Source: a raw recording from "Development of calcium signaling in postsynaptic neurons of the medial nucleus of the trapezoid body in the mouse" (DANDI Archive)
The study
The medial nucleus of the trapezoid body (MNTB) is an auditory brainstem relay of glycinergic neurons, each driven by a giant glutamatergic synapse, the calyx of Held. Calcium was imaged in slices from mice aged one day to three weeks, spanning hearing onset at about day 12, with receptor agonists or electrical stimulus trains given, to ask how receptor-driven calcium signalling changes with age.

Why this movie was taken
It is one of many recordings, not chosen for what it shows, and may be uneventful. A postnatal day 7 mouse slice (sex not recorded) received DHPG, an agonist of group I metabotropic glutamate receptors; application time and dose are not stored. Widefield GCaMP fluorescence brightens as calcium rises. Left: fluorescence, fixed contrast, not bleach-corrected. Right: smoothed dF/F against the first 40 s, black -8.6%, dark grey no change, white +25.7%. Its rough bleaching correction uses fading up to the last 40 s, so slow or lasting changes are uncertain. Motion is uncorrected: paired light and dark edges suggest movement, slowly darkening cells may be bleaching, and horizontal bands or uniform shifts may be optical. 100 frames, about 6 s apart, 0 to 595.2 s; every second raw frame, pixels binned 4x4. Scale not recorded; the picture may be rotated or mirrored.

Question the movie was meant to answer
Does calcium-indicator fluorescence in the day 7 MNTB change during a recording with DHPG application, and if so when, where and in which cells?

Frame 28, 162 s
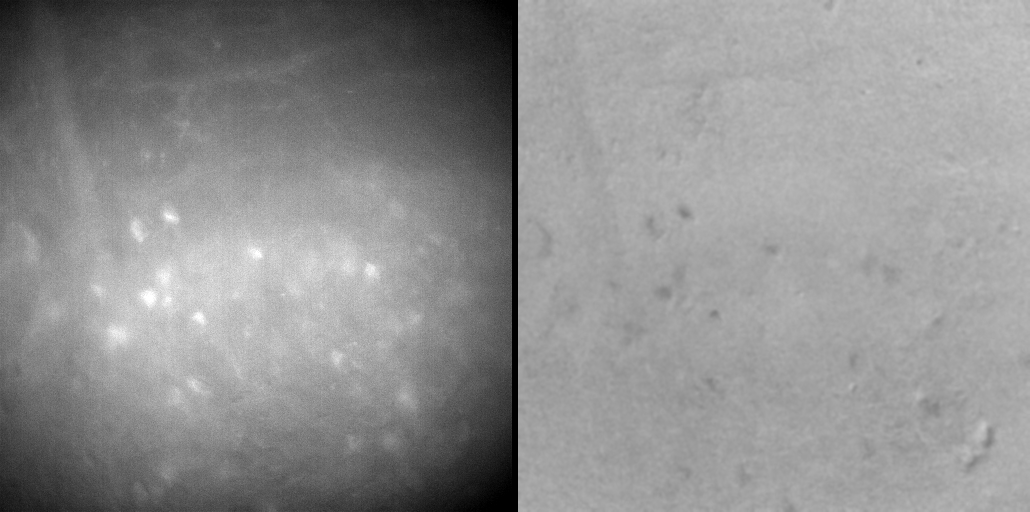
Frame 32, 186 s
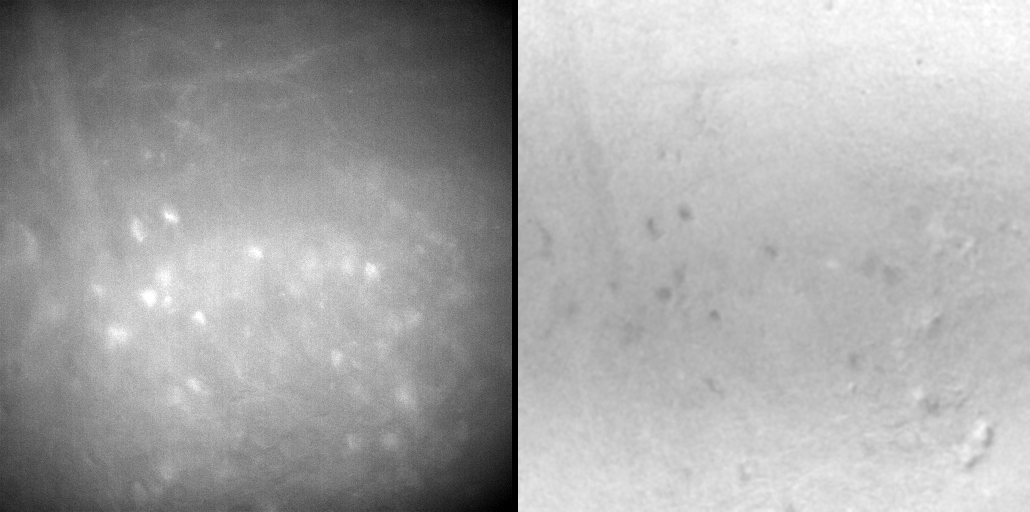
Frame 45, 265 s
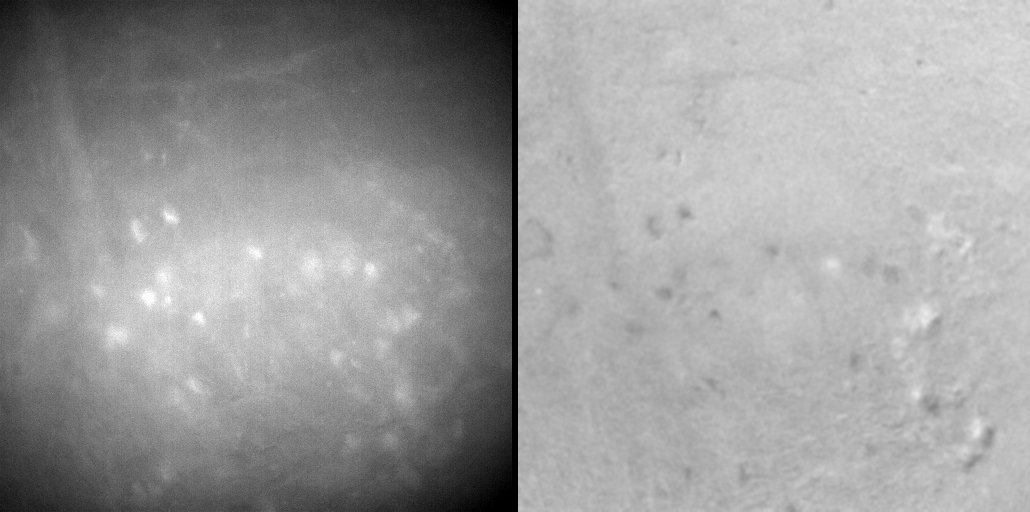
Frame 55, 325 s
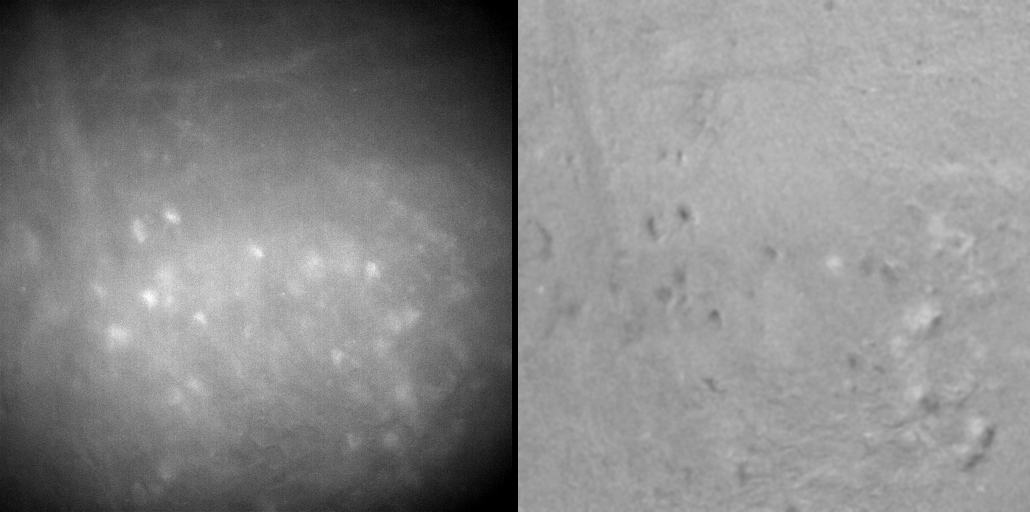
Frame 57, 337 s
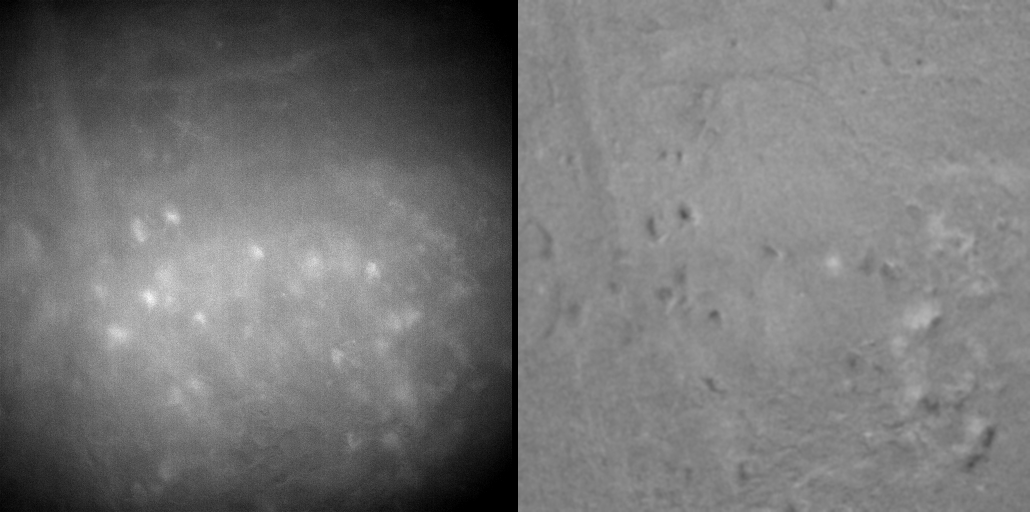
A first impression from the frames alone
One initially dim neuron rises slowly, holds a plateau and partly recovers while its nearest neighbours do not change with it. Seen: the soma is absent from the dF/F map at 144-150 s and faint by 162-168 s. It is clear by 216-234 s, holds to about 373 s, weakens from about 391 s and is only a trace at 595 s. The patch is round, stays in place and has no dark partner. The central neuron on one side and the dark pair on the other were dark before it rose and stay similarly dark through its rise and fall. A simple sideways shift or uniform refocus should have changed these neighbours on the same schedule. Established: group I mGluRs can raise calcium through IP3-dependent store release and later entry. Inference: this is the best candidate for a slow, non-oscillating DHPG response in a minority of cells. A very local depth change is not excluded.

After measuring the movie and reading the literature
A dim neuron slowly brightens after apparent drug arrival
In a slice of newborn mouse brainstem, one dim nerve cell and about five spots at one side of the picture slowly brightened during what looks like a three-minute drug application and then faded partly or fully, while that cell's nearest neighbours did not.

What is missing comes first. This slice has no antagonist, vehicle, calcium-insensitive marker, depth series or drug time, so the receptor and the calcium source cannot be tested here.

MNTB neurons carry group I metabotropic glutamate receptors, and in the first postnatal week DHPG raises their calcium. The first reader picked one dim soma that brightened slowly while its neighbours did not. That observation holds, for one cell. Against a surrounding ring it was flat to 150 s, rose from 156 s, reached about 30 counts against a baseline SD of 0.86, fell from about 370 s and kept 44%. Moving the baseline image by the measured shifts predicts a hump of 0.2 counts; the observed hump is 20.4, and 200 random positions reached at most 6.4. Integrated excess doubled with the edge unchanged, which a simple refocus should not do. The central neuron and the dark pair showed no hump, although the central cell was partly clipped.

The cell is not alone. Five spots on the right have humps beyond what sideways motion predicts, but they lie where tissue moved most and where the local null is wide. Over all local bright spots, 9 of 127 exceeded 5 counts, two of them on this soma and one within the null.

The whole field brightens between half-levels at 144 and 331 s, about the paper's 3-minute application. I infer that this marks DHPG. The soma follows by 24 s and outlasts the haze, so it is not scaled haze. The haze extends beyond the nucleus and its source is unresolved.

A slow calcium response to DHPG is the best account, at about 75%. Depth change may explain part of the incomplete recovery. 'A minority of cells' is unsafe: bright cells may be damaged or saturated, and 5 of 11 bright left and central spots were partly clipped. My idea that only dim cells respond failed (r -0.04).

Repetition is limited. Of three other P7 DHPG movies, one shows the response clearly (17 of 34 spots), one is confounded by movement (9 of 86) and one is near chance (6 of 70). Controls gave 2 of 89 at P14 with GABA/glycine, and 17 of 75 at P21 with DHPG, of which only 3 exceeded 2%. The P21 figure is not a clean absence.

Binning, frame skipping and display scaling can clip or blur cells but cannot make this unclipped soma rise and fall over minutes; even and odd frames agree.

The source paper reports DHPG responses at P7, blocked by mGluR1 and mGluR5 antagonists. Sustained DHPG signals are known in cortical neurons. The finding is real but ordinary.

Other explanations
1) Local focus change exposing a deeper soma. FOR: right side moves 4-5 px; the soma's profile turns from flat to centre-peaked; the signal does not fully reverse; neighbours slowly lose sharpness. AGAINST: integrated excess doubles with the edge unchanged; neighbours lack this course. The motion-only test covers sideways motion, not depth. About 12% as main cause; likelier for the residual.
2) Lateral movement. AGAINST: motion-only hump +0.2 for the soma. Under 2%. Less excluded for the right-side spots, whose registered and unregistered humps differ (for example 16.4 against 10.9).
3) Haze or lamp scaling. AGAINST: the soma starts about 24 s after the haze and remains near maximum at 361 s when the haze is back at baseline. Under 3%.
4) Bleaching correction, display or frame skipping. AGAINST: present in uncorrected counts, soma 0.07% clipped, even and odd frames give +27.2 and +27.6. Under 1%.
5) Spontaneous or indirectly evoked calcium rise. Shared timing argues against chance, but indirect excitation by released transmitter is not excluded. About 8%.

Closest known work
PMC13679670 (opened) is nearest: same preparation, age and agonist, with DHPG raising somatic calcium. Left over as new is only the description of this one slow cell with late onset and incomplete recovery beside unchanging neighbours, which is not a new phenomenon.
PMC5735122 (opened): 200 uM DHPG in cultured mouse cortical neurons gives a rapid peak then a sustained signal needing store-operated entry. Same sustained phase; no fast peak is seen here at 6 s sampling.
PMC3197673 (opened; searched passages and abstract opening only): DHPG mobilises calcium in dissociated rat hippocampal neurons via mGluR5 and ryanodine-sensitive stores, with PLC/IP3 said not to be involved.
PMC2699468 (not opened, abstract opening only): a DHPG preparation with mGluR-independent effects, a caution.

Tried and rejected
Wrong gamma direction rejected. First registration script failed. A pure lamp-gain account of the haze was checked: fit slope 1.07, intercept 41 counts, broad map; its source stays open.
MEASUREMENTS AGAINST MY READING: dim-only responders not supported (r -0.04; rec_16244115 bright half 10 of 17, dim half 7 of 17). 5 of 11 bright left/central spots had over 1% clipped pixels, up to 32%, and the central neighbour 5%, so silence in bright cells is weakened. Right-side spots are only modestly above local null. At (420,220) excess within 20 px is negative throughout. P21 control 17 of 75. rec_16244305 gave 4 positive and 14 negative, then 7 and 4, spots in its two haze pulses. One spot on the left (246,332; +6.2) lies within the null; (330,384) and (434,239) had wrong time courses.
PROCESSING: 4x4 binning, every-second-frame sampling and 8-bit rescaling could blur shape, hide events faster than 6 s and clip bright cells; they could not create a 200 s rise and fall in an unclipped soma. Literature searches found nothing closer.

